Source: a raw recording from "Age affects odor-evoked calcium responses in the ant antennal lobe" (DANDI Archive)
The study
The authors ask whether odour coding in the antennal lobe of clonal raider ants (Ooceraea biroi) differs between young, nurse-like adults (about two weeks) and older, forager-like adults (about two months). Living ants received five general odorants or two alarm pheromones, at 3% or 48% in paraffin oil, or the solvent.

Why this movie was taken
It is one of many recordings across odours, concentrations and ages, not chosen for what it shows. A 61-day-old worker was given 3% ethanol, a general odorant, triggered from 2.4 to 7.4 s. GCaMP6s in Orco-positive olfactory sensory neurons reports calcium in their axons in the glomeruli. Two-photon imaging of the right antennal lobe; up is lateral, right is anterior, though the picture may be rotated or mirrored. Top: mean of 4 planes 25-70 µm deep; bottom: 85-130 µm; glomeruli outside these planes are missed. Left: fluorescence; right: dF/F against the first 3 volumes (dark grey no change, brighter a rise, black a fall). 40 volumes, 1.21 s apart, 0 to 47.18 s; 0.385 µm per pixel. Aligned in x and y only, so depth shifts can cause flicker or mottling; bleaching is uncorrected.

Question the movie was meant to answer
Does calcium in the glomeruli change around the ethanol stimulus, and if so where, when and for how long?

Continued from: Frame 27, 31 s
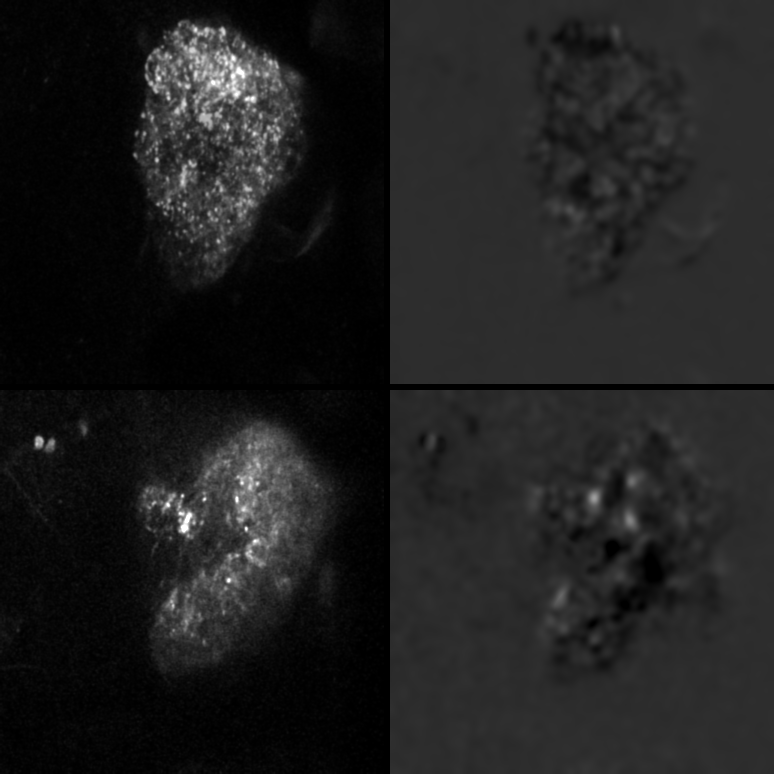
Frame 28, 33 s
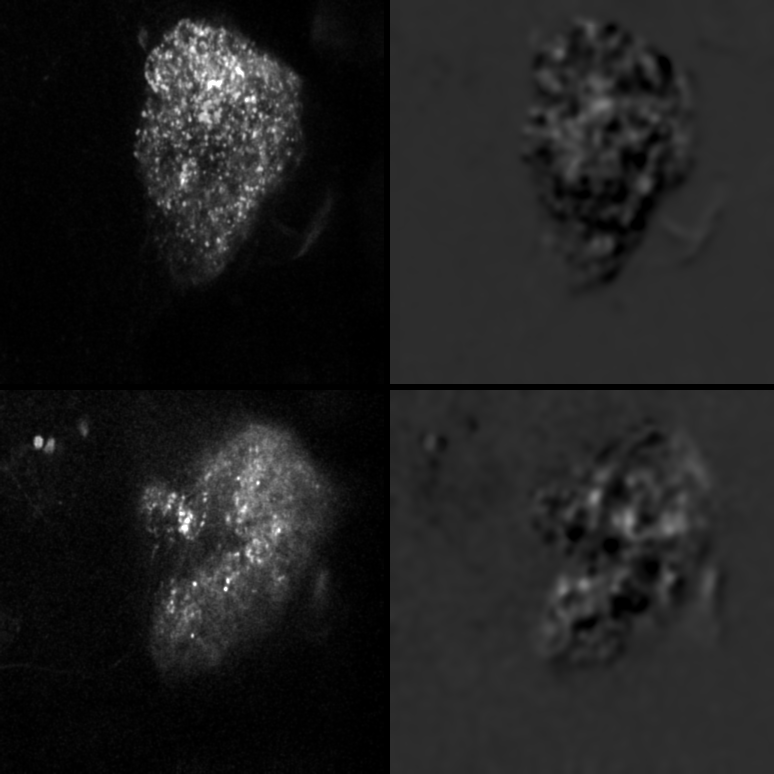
The brain has probably shifted in depth again within about two volumes, and the sensory terminals show no clear ethanol response some 25 s after odour off. Rises and falls strengthen together across the superficial lobe, with falls gathering in its narrower half, and the small structure just outside its edge reappears. Deeper down, the cluster loses its loops, single bright puncta appear toward the narrow end, and the long, fine process returns. A structure outside the deep neuropil also rises, which input to glomeruli could not explain.

The superficial rises are weaker than at 29 and 30 s but in much the same arrangement, including a faint version of the earlier patch, so the brain probably moved the same way by a smaller amount.

The mid-neuropil rise strengthens with the shift, and a second, broader one joins it toward the outer side. Slow, spontaneous calcium entry cannot be excluded, but the second arrives with the displacement and raw fluorescence there changes little. The compact rise beside the cluster is only slightly weaker and persists on its punctum.

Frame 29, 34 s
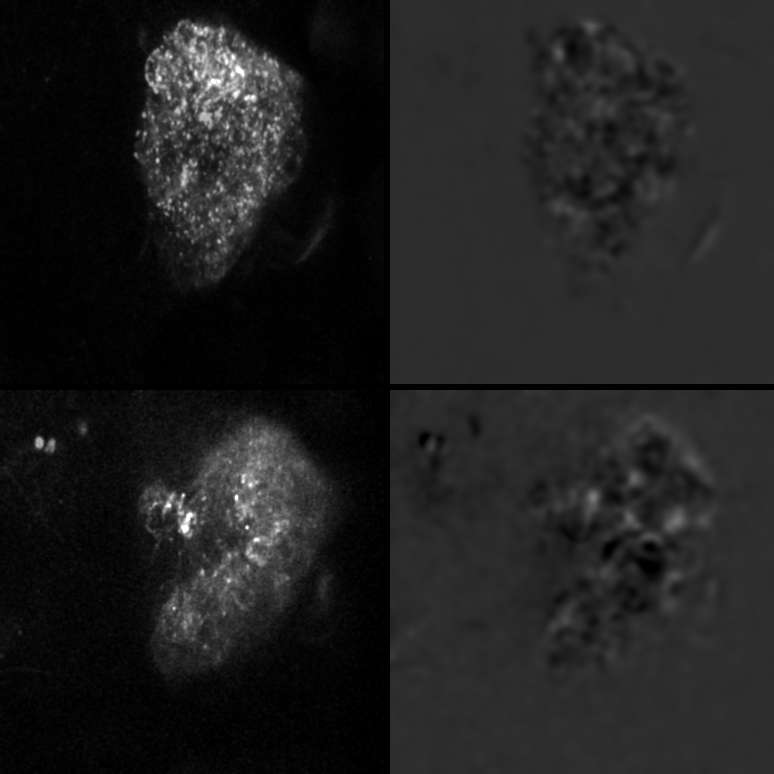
The brain has sprung back toward its resting depth within one volume, and the sensory terminals show no clear ethanol response about 27 s after odour off. Superficial rises and falls shrink together as the lobe regains its rounded rim of terminals and the small structure outside its edge fades. Deeper down, the cluster recovers its loops, the isolated bright puncta mostly disappear, and only a trace of the long process remains.

The return is incomplete: the paired spots outside the lobe now show stronger falls, and arcs of rise and fall alternate around bright terminals in the mid-neuropil, as expected from slightly displaced rims.

The mid-neuropil rise shrinks, but the outer one stays in place and becomes more compact, so the 33 s note tied it too closely to that shift. Slow, spontaneous calcium entry is possible there and at the persisting rise beside the cluster, though residual displacement could explain both.

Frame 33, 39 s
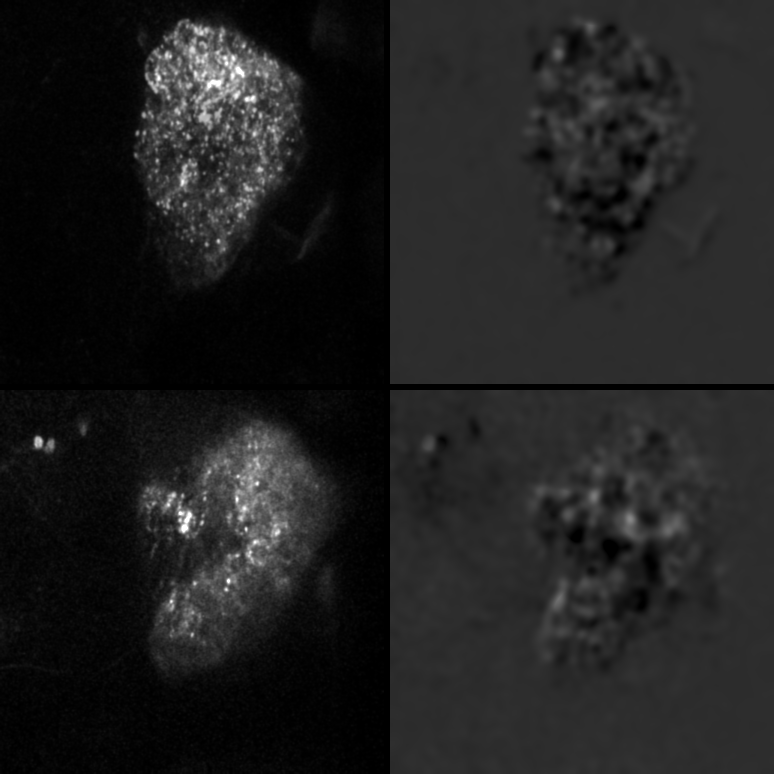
The sensory terminals still show no clear ethanol response about 31 s after odour off, and the brain has probably drifted in depth again over the last two volumes. The superficial axons stayed quiet through 36 s. Rises and falls then strengthened together, with the strongest falls in the lobe's narrower half. The rounded rim of terminals survives, so this shift is probably smaller or in a different direction from earlier ones. Deeper down, the cluster breaks from loops into separate puncta, new puncta appear toward the narrow end, the long, fine process returns, and the paired spots lose much of their fall.

Three deep rises hold their places through the steadier volumes: beside the cluster, in the mid-neuropil and toward the outer side. That keeps slow, spontaneous calcium entry possible. At 39 s the first is almost unchanged by the shift, while the mid-neuropil one strengthens with it, so tissue depth explains more of the second than of the first. Their late appearance still argues against a direct ethanol response.

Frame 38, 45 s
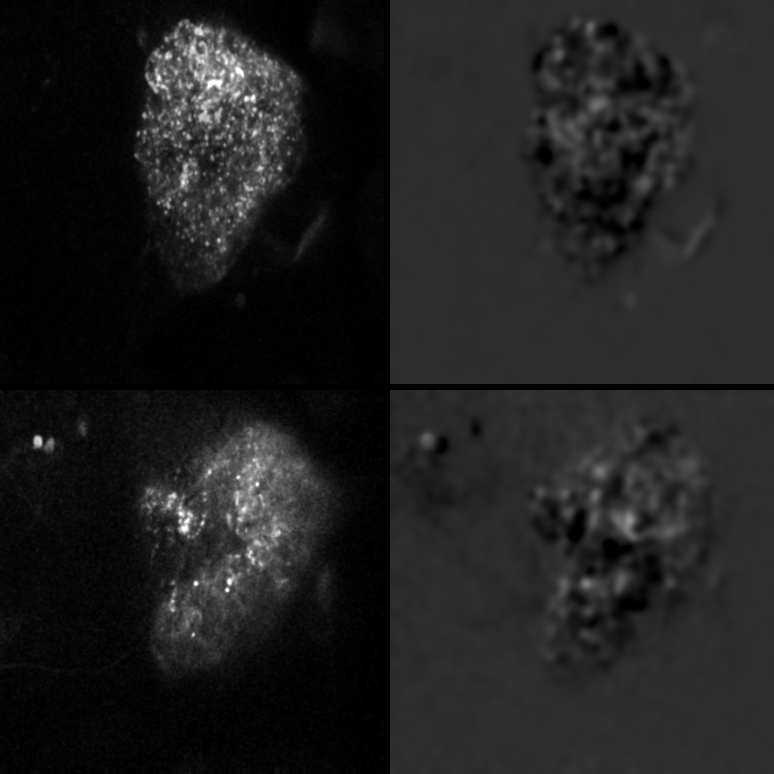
The brain springs back toward its resting depth for a single volume at 41 s, then shifts away again by 42 s and stays displaced, while the sensory terminals show no clear ethanol response almost 38 s after odour off. The 39 s shift was therefore part of another abrupt excursion, which deepened at 40 s, rather than the drift I suggested. Superficial rises and falls shrink together at 41 s and return together. By 45 s the thin process and the small structure outside the lobe also rise, and neither is glomerular. A structure beside the deep neuropil brightens at 42 and 44 s as well.

The rise beside the cluster stands out at 41 s mainly because its neighbours fade; its own brightness changes little across the rebound and declines only slowly. It therefore does not simply follow these abrupt shifts, and slow calcium decay, bleaching or gradual drift would fit. The mid-neuropil rise survives both positions, smaller at 41 s, leaving slow, spontaneous calcium entry possible there, though lasting displacement could explain it too.

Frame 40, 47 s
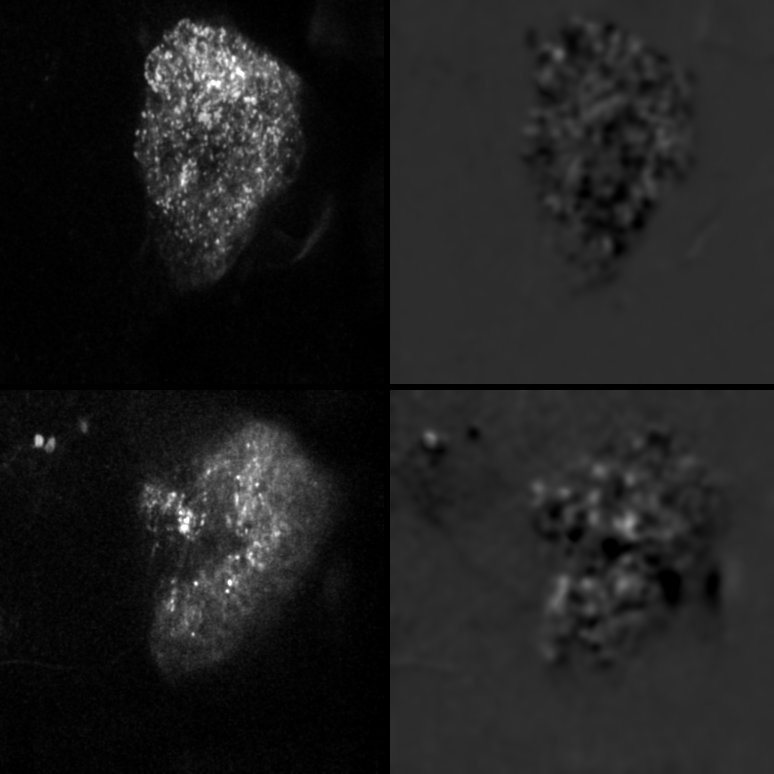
The sensory terminals end the recording, almost 40 s after odour off, with no clear ethanol response, and the brain is probably still moving. Superficial rises and falls strengthen together at 46 s, then shrink at 47 s as the small structure beside the lobe fades, a partial return toward resting depth. The deep tissue does not settle with it: the fine processes beneath the cluster remain, and a structure beside the neuropil fades, leaving a sharp fall outside the lobe and another inside its edge. Opposite trends at the two depths suggest that the tissue tilts or deforms as well as shifting.

The mid-neuropil rise persists, so slow, spontaneous calcium entry remains possible, but lasting displacement could produce it too. Rises toward the narrow end, which have come and gone with earlier excursions, are best read as displacement.

Overall, this worker's imaged glomeruli show no calcium rise reliably tied to 3% ethanol. The one stimulus-timed rise is in the beaded arbor outside the deep lobe, from 4 s to about 10 s, and it has not recurred. Weak glomerular input hidden by movement, or responses outside these planes, cannot be excluded, and one trial says nothing about age.

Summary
Olfactory sensory neurons carry odour signals from the antenna to the antennal lobe, where axons sharing a receptor type converge on a glomerulus. GCaMP6s reports calcium entering their terminals, so an effective odour should raise dF/F in the same glomeruli while it is present and briefly afterwards. In this worker the clearest stimulus-timed rise lies outside the glomeruli: a sparse arbor of beaded processes beside the deep lobe brightened abruptly at 4 s, peaked about 40% above baseline at 5 s, stayed high through the ethanol and faded by 11 s. Inside the lobe, a superficial patch rose from 2 to 4 s, largely faded at 5 s, returned at 7 s and vanished by 8 s. Falls around it came and went with it while different terminals entered view, so the brain was probably moving in depth. Similar excursions without odour peaked near 19, 30, 33, 40 and 46 s and recreated the patch, but never the arbor's rise. Small deep rises emerged from about 11 s and some lasted many volumes. By 47 s the deep tissue had still not returned to its starting state.

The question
Calcium does change around the stimulus, but I can place the change with confidence only outside the glomeruli. The beaded arbor, with a fibre running from it, is raised from 4 to about 10 s, through shifts that made the superficial patch come and go. In another recording of this ant with 3% ethanol, the same arbor rises at the same moment, to nearly three times baseline, and fades over about 12 s after odour off. It showed no comparable rise in a trial with 3% 4-methyl-3-heptanol, and I saw none in two other ants given ethanol. No glomerulus shows a rise that I can tie to ethanol: the superficial patch has most of its strength already at 2 s and returns at 29-30 s with its falls, and the deep lift at 7 s accompanies a rise outside the lobe. A weak response could be hidden by movement, subtracted in the 2 s baseline volume, or lie in unimaged glomeruli.

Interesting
1. The responding arbor is not obviously part of the antennal lobe. In a mosquito, Orco-positive neurons of the mouthparts project to the suboesophageal zone (PMC5063964), so these could be sensory axons with another target, or other cells carrying the reporter. I am fairly confident of the response, but not of the cells or of ethanol rather than airflow as the cause. Solvent trials, more odours, and co-staining GCaMP with Orco while tracing the fibre would test this.

2. The brain repeatedly leaves and regains its resting depth, often within one or two volumes. Muscle contraction or haemolymph pumping could drive this. I am fairly confident of movement, but not of its cause; one excursion during the pulse proves no link to odour. Filming the antennae and mouthparts across solvent and odour trials, with faster volumes, would test it.

3. A single punctum beside the deep cluster brightens from about 15 s, levels off near 22-28 s and declines slowly, hardly affected by the abrupt shifts, whereas the mid-neuropil rise (28-47 s) strengthens with them. The first could be slow spontaneous calcium in one terminal or slow drift; my confidence is low. A calcium-insensitive red marker with three-dimensional registration, plus recordings without odour, could separate these.

